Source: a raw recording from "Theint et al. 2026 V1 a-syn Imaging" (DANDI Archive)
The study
Thy1-jRGECO1a mice were injected in primary visual cortex (V1) with alpha-synuclein pre-formed fibrils, which seed aggregates like those of Lewy body dementias, or with a control solution. They were imaged awake through a cranial window over the following months.

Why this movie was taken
It is one of many recordings made to compare spontaneous and visually evoked activity. It shows head-fixed mouse 698, 4 months after injection; which injection is not stated. Two-photon imaging, upper layers of V1, exact depth not given. jRGECO1a is a red calcium indicator that brightens when neurons fire; it does not report aggregates. Left: fluorescence, fixed contrast. Right: same field, dF/F above each pixel's 30th percentile, 0% black to +75% white; faint flickering grain is photon noise. By protocol, gratings in one of 8 directions were shown to the opposite eye for 1 s, then 3 s of gray; onsets and directions are not in the file. The clip runs 0 to 59.6 s, 150 frames, 0.4 s apart (four 10 Hz frames averaged), cut from a longer recording. Frames were rigidly aligned and smoothed; depth motion and bleaching are uncorrected. Pixels 1.1 µm. Nobody chose it for content.

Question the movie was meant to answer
Which cells in this field change in fluorescence during grating presentation, when, and by how much?

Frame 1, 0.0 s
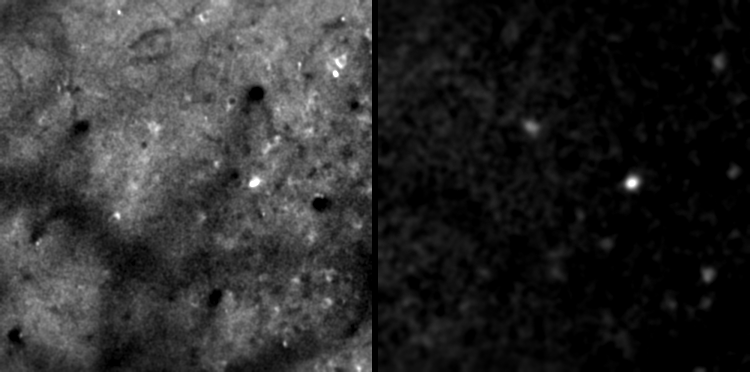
The field is a living patch of upper-layer V1, where excitatory neurons, the main cells that Thy1 lines label, sit among a felt of dendrites and axons. When a neuron spikes, calcium enters through voltage-gated channels and binds jRGECO1a, which brightens within tens to hundreds of milliseconds and fades more slowly, so each flash outlasts its spikes. In healthy mouse V1, many neurons prefer particular grating orientations or directions, and firing is sparse. The recording probes which cells the gratings recruit, against spontaneous firing, in cortex that may or may not contain seeded alpha-synuclein.

At this moment the network is mostly quiet, with one cell strongly active. A compact, soma-sized source right of centre reaches the top of the 75% dF/F scale, probably from a recent burst of spikes. A few other cells, mostly on the same side, are weakly raised, and the surrounding neuropil is near baseline. Cell bodies are easier to pick out there, while the other side looks like diffuse neuropil, perhaps because the plane tilts toward layer 1. Blood vessels, lacking indicator, leave dark round profiles and broad shadows. Bright specks with no dF/F may be indicator accumulated in lysosomes, or lipofuscin. A single frame cannot say whether a grating drove this activity.

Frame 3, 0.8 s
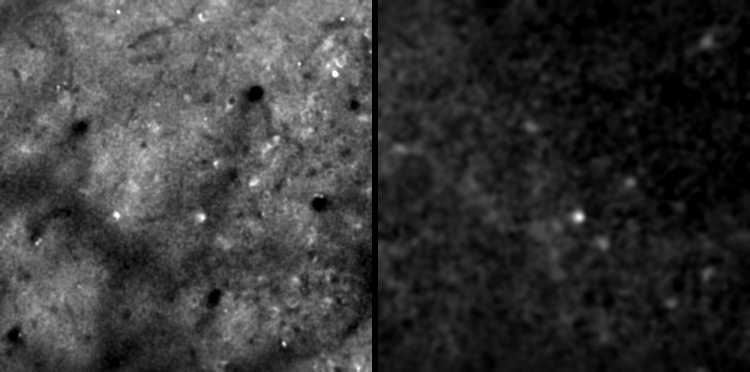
Activity passes from one sparse group of neurons to another while the surrounding neuropil rises slightly. The cell that was strongly active has stopped bursting: its jRGECO1a signal drops to roughly half by 0.4 s and is faint by 0.8 s, as expected when calcium is pumped out and unbinds from the indicator without new spikes to replace it. A neighbour nearer the centre, nearly silent before, reaches the top of the scale at 0.4 s and is only slightly dimmer at 0.8 s, so it probably fired a burst within that first 0.4 s. Two other small sources rise weakly at 0.4 s and fade.

The neuropil also brightens broadly at 0.4 s, then partly subsides. This probably sums weak calcium signals in many axons and dendrites, driven by visual input or an arousal change, though a small depth shift could contribute. A grating response should recur on the 4 s cycle; one event cannot show that.

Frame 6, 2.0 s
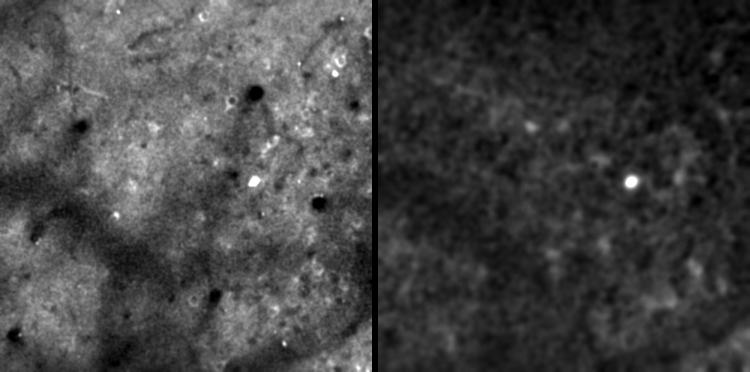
The cell right of centre that opened the clip fires again, now strongly and for longer, within a brief network-wide rise. Its jRGECO1a signal had fallen to about 27% dF/F by 0.8 s, then exceeds the 75% scale from 1.2 through 2.0 s. In Thy1-jRGECO1a mice the signal halves within 110 to 180 ms of the last response peak (anesthetized V1, PMC6181368), so staying saturated this long probably needs continued spiking. A neighbour on its outer side responds more briefly, near 70% at 1.2 s and about half that by 1.6 s, while several cells farther from the centre rise modestly.

The neuropil brightens sharply across the field at 1.2 s, to a median near 17%, more than at 0.4 s, then subsides. Synchronous input to many fine processes could do this, from a grating or a change in arousal; in other mouse V1 recordings gratings drive neuropil more reliably than nearby somata (PMC5519560). A thin process on the soma-poor side lights up at the same moment while the vessels and bright specks around it keep their outlines, so calcium is a likelier cause than refocusing, though a small depth shift cannot be excluded. A response lasting about a second would suit a grating, but spontaneous firing remains possible.

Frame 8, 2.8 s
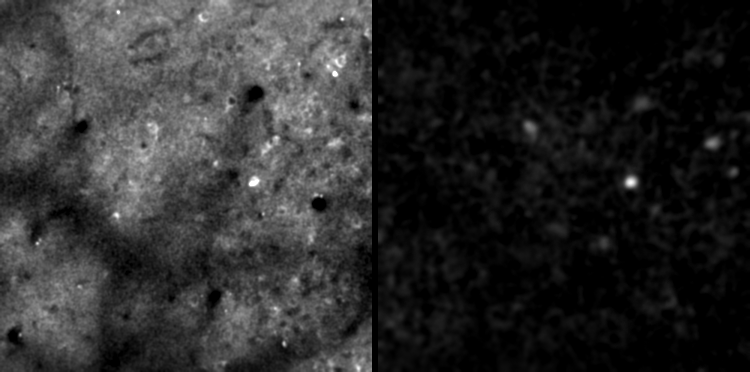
The network-wide rise ends while a few neurons remain active or become newly active. The strongly active cell right of centre stays above the dF/F scale at 2.4 s, then dims slightly to about 65% at 2.8 s and remains the brightest source. That fits firing that has only just slowed or stopped, with calcium now being cleared. The small source on the other side of centre persists, and by 2.8 s three more modest sources appear, two near the outer edge and one farther up, so recruitment is sparse and not synchronous with the large cell.

The neuropil falls from about 11% to 8% and then to near baseline, as expected if shared input to many fine processes wanes; with an indicator this fast, calcium clearance can account for the pace. The thin process fades along with it, as an active neurite would. A small depth shift may add to this, since the soma on the other side of centre changes from a filled patch to a ring between 2.4 and 2.8 s. The new sources appear after the shared rise has ended, so they are not clearly grating responses.

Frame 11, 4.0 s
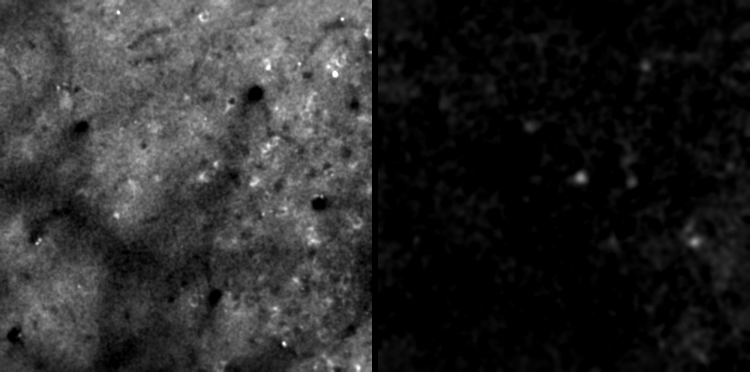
The network stays in its sparse state, with activity passing from one neuron to another and no new field-wide rise. The strongly active cell right of centre drops sharply by 3.2 s, recovers slightly at 3.6 s, then becomes faint. This is mostly calcium clearance after firing; the small rebound could be a few added spikes or a depth shift. The brighter outer-edge cell fades by 3.6 s.

A cell below and outward of it rises weakly at 3.2 s, peaks at 3.6 s and is already dimmer at 4.0 s, suggesting a short burst. As it declines, a cell nearer the centre, barely raised at 3.6 s, becomes the other main source.

The neuropil is near baseline through 3.6 s, with a faint return at 4.0 s, mainly around the outer cell. Depth still matters: as the small source on the other side of centre fades, its ring-shaped soma disappears while other cells become clearer. These staggered onsets do not resemble a shared grating response, though differing preferences and spontaneous firing remain possible.

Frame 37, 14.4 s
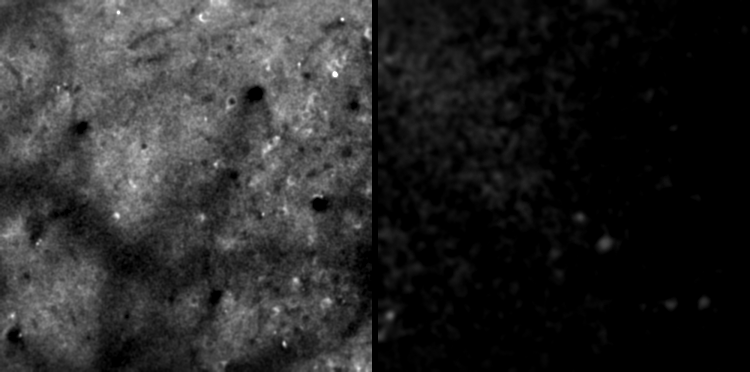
The network pulses twice more before this stretch ends with a third, each pulse recruiting a different mix of cells. At 5.6 to 6.0 s the neuropil rises as strongly as at 1.2 s, the cell right of centre saturates again, and a lower cell on the soma-rich side reaches about 50% dF/F. At 9.6 to 10.0 s the lower cell exceeds the scale during the next pulse. A cell near the centre reaches the top of the scale at 13.6 s with the third. These pulses are about 4 s apart, as grating responses would be, though a weaker rise at 11.2 s does not fit.

Other cells fire outside the pulses. One on the soma-rich side and another at the upper outer edge saturate at 8.8 s, before the neuropil peaks, and from 10.8 to 12.4 s several neighbours light up and fade in turn, probably spontaneously.

By 14.4 s the soma-rich side is back at baseline. The central cell falls from about 59% to 16% within 0.4 s, a pace calcium clearance can explain, since jRGECO1a in Thy1 mice halves in under 0.2 s (PMC6181368). Vessels and unlabelled nuclei keep their outlines, so nothing points to a large depth shift. A weakly active neighbour remains.

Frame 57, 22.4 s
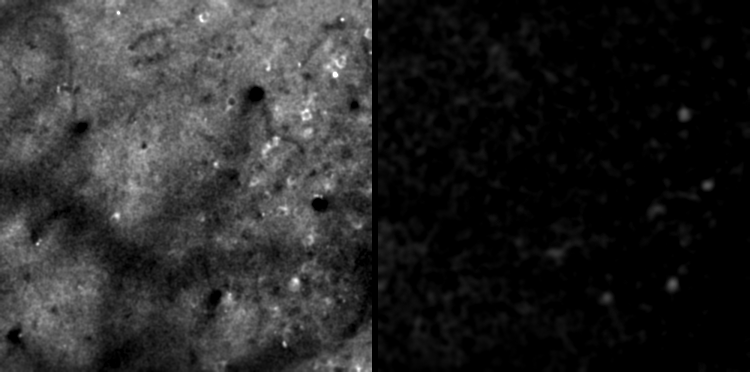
The network keeps pulsing about every 4 s, with sparse firing in between. After a nearly silent field at 15.2 to 15.6 s, a forked process on the soma-poor side brightens at 16.8 s. The neuropil then rises at 17.6 to 18.0 s, one cycle after the pulse at 13.6 s, and an outer cell on the soma-rich side reaches about 70% dF/F before fading by 18.4 s. The next pulse follows at 21.6 s, again one cycle later. A weaker rise at 19.2 s does not fit, but the regular series favours grating drive.

Between pulses cells take turns. Two on the soma-rich side brighten at 18.8 s; another is bright at 20.0 s, and as it dims a cell below it rises, along with one at the outer edge and a ring-shaped soma on the soma-poor side, so excitatory cells lie there too. The lower cell rises to about 40% from 19.6 to 20.0 s, fades, then climbs with the pulse and exceeds the scale at 22.0 s, probably a second, larger burst.

At 22.4 s that cell drops to about 23% as the field darkens, while a ring-shaped soma higher on the soma-rich side starts to brighten, its neighbours unchanged. This looks like calcium clearing in most processes while one more cell fires.

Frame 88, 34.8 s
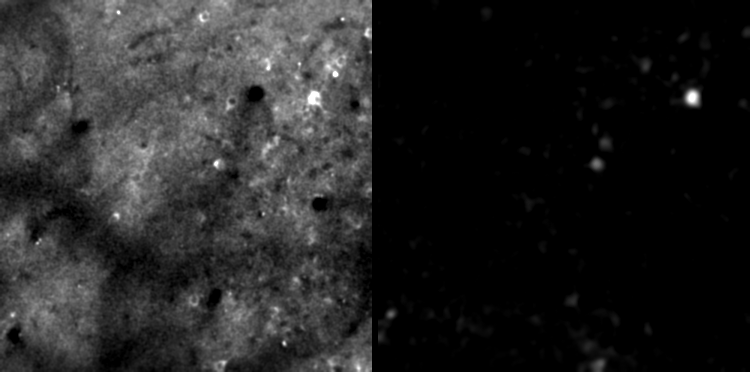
Two kinds of timing now separate: cells that fire with the shared pulse and one that fires just after it. The pulses at 25.6 to 26.0, 29.6 to 30.0 and 33.6 s keep the 4 s spacing, which strengthens the case for grating drive. The lower soma-rich cell exceeds the scale at 25.6 and 26.0 s, with the cell near the centre, then is silent in the next two pulses, as a selective neuron might be. At 33.6 s cells above and below the central one are raised too. A thin process on the soma-poor side again lights up with these pulses, at the same place and with its surroundings unchanged, so it probably carries pulse-locked calcium.

As the field falls below baseline, one cell in the upper soma-rich side does the opposite. It saturates at 26.8 s, reaches about 64% dF/F at 30.8 s and the top of the scale at 34.8 s, each time about 1 s after a pulse. Its outline is constant and its neighbours do not change, so it is probably firing, perhaps to the end of a grating, rather than coming into focus.

Firing between pulses continues: the central cell is raised at 27.6 to 28.4 s and at 32.8 s, before the last pulse, so it is not driven by pulses alone.

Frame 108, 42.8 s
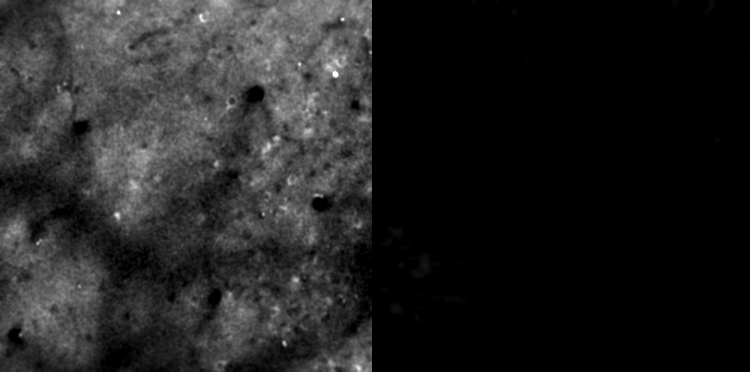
The network gives a small pulse at 37.6 s, on the 4 s rhythm, and then a longer, irregular episode from 39.6 to 41.6 s before the field falls below baseline. The cell near the centre rises with the first. The second begins more than a second early and outlasts a 1 s grating, so arousal or movement is a good candidate, probably overlapping the pulse expected near 41.6 s.

During that episode a branched source on the soma-poor side lights up, peaks at 40.4 to 40.8 s and fades by 41.6 s. Its bright triangular part is about as large as an active soma elsewhere in the field, so it is probably a pyramidal cell body with a forking dendrite, filled with calcium by a burst. One branch is brightest at 40.0 to 40.4 s and the other by 40.8 s, which could be branch-specific calcium or a slight depth shift. On the soma-rich side, one cell near the lower margin exceeds the scale at 40.8 s and dims, while the lower cell above it is near the top of the scale at 41.2 and 41.6 s.

The cell that fired just after three successive pulses is silent at 38.8 s, so it does not follow every one; only a lower-edge soma is notably raised then.

The field is dark by 42.4 s. Calcium clearance can explain the fall, but not why it goes below baseline; blood absorption or slight movement may add.

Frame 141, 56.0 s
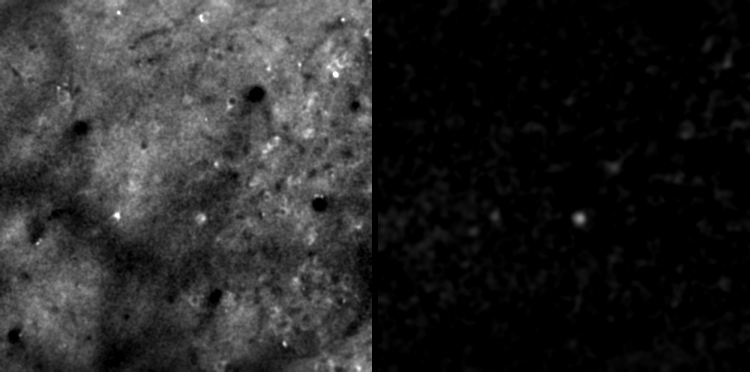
The network resumes its pulses after the loss at 42.8 s, so that loss was temporary. The neuropil rises at 44.8 to 45.6, 49.6 and 53.6 s, each about 4 s from the last, which strengthens the case for grating drive. The cell near the centre joins at 45.6 s. The lower soma-rich cell is weak in that pulse, near the top of the scale at 49.6 s with a second cell below it, and saturated from 53.2 to 54.0 s. Its fall to about 29% at 54.4 s fits fast calcium clearance. It therefore responds to some pulses and not others, as a neuron selective for grating direction might.

Several cells fire between pulses. While the field is dark at 50.8 to 51.2 s, a cell beside a vessel reaches about 70% dF/F with a short stub of process, and an upper outer-edge cell rises from 52.0 s to about 60% at 52.8 s, then fades. The earlier off-beat rises (11.2, 19.2, 31.2 s) share one position in the cycle, but most cycles show none there, including the three here, so they look sporadic rather than part of the rhythm.

The cell near the centre, bright at 53.6 s and silent by 55.2 s, returns at 56.0 s as the main source. That 2.4 s gap suggests spontaneous firing.

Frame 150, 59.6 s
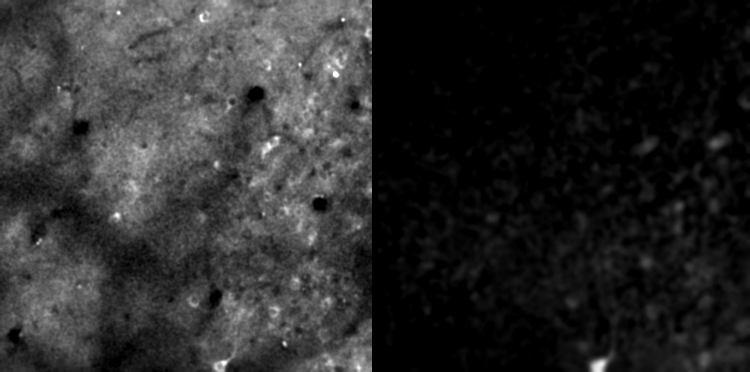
Firing passes between small groups of neurons, and the strongest recruitment now falls between the expected pulses. At 56.4 s the neuropil rises to about 7% as the cell near the centre saturates, the cell right of centre reaches about 70% dF/F for the first time since early in the clip, and a cell on the soma-poor side joins them. This comes 2.8 s after the pulse at 53.6 s, so it is probably spontaneous or arousal-linked. A lower outer-edge cell follows, exceeding the scale at 56.8 s and staying bright at 57.2 s before falling to 30% by 57.6 s, as a burst followed by clearance would.

At 57.6 s, one 4 s cycle after the last pulse, the neuropil rises only to about 4%, the weakest of the series. The lower soma-rich cell reaches about 50% with it and two or three others on that side light up, so the rhythm persists but recruits less. By 58.4 to 59.2 s the field is dark.

At 59.6 s a soma at the lower edge, faint 0.4 s earlier, reaches about 70% dF/F along with a thin process. It is the edge soma that was raised at 38.8 s, and it again fires outside a pulse, so probably a spontaneous burst filled soma and dendrite with calcium.

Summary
Excitatory neurons in this patch of V1 fire sparsely, and jRGECO1a reports the calcium that enters with their spikes. Single cells carried most of the activity, often for about a second: a cell right of centre at 0.0 s, again from 1.2 to 2.8 s and at 5.6 s, and others near the centre at 13.6 and 32.8 s.

Against this, the neuropil brightens near 1.6, 5.6, 9.6, 13.6 s and so on to 57.6 s, about every 4 s and by roughly 4 to 17%. Two other grating recordings, one from this mouse, show the same rhythm strongly; two spontaneous recordings, one from this mouse 2 months later, show no comparable one. The gratings therefore very probably drive it.

The pulses often end within 0.4 s, as at 14.4, 22.4 and 42.4 s. That fits calcium clearance, because jRGECO1a in Thy1 mice halves in 110 to 180 ms (PMC6181368). Structure shows no large shift then, so depth motion is not needed, though a small one cannot be excluded. Dips below baseline remain unexplained.

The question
The movie answers it partly. Of 46 active sources tested against their surrounding neuropil, 12 brighten consistently with the pulse and one just after it; fewer than one would by chance. The cell near the centre is the most regular, reaching about 35 to 75% dF/F in every cycle, but it also fires between pulses. The lower soma-rich-side cell is the best selective candidate: about 75% or more near 10, 22, 26, 41.6, 49.6 and 53.6 s, about 50% near 5.6 and 57.6 s, and weak or absent on other pulses. A thin process on the soma-poor side also brightens in every cycle. The cell right of centre fired in and out of pulses, and the edge soma at 59.6 s (about 70%) between them.

Onsets and directions are missing and saturation hides peak size. Locked cells therefore cannot be assigned a tuning, and single events cannot be split firmly into driven and spontaneous. The movie also cannot show an effect of alpha-synuclein.

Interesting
1. One cell in the upper soma-rich side fires about 1 s after pulses, at 14.8, 26.8, 30.8 and 34.8 s, always at the same point in the cycle, when the field is dark. It may respond to grating offset. Confidence is moderate in the timing and low in the cause; the stimulus log would test it.

2. The lower cell's strong responses near 10 and 22 s recur near 42 and 54 s, and that near 26 s more weakly near 58 s, eight cycles apart, as for a repeating direction sequence. Confidence is low: the response near 50 s has only a weak partner near 18 s, and the whole population is barely more alike eight cycles apart than at other gaps.

3. The neuropil pulse might combine visual input with movement or arousal evoked by each grating. Light leaking from the screen is an unlikely main cause, because vessel lumens and shadows brighten roughly in proportion to their baseline rather than by the same amount as tissue. Blank trials, pupil and running records would separate the rest.

4. A branched source lit up between 40.0 and 41.2 s, probably a pyramidal cell body with a forking dendrite filled by a burst. Confidence is moderate on identity and low on why its branches peak at different moments. Fast volumetric imaging would tell.

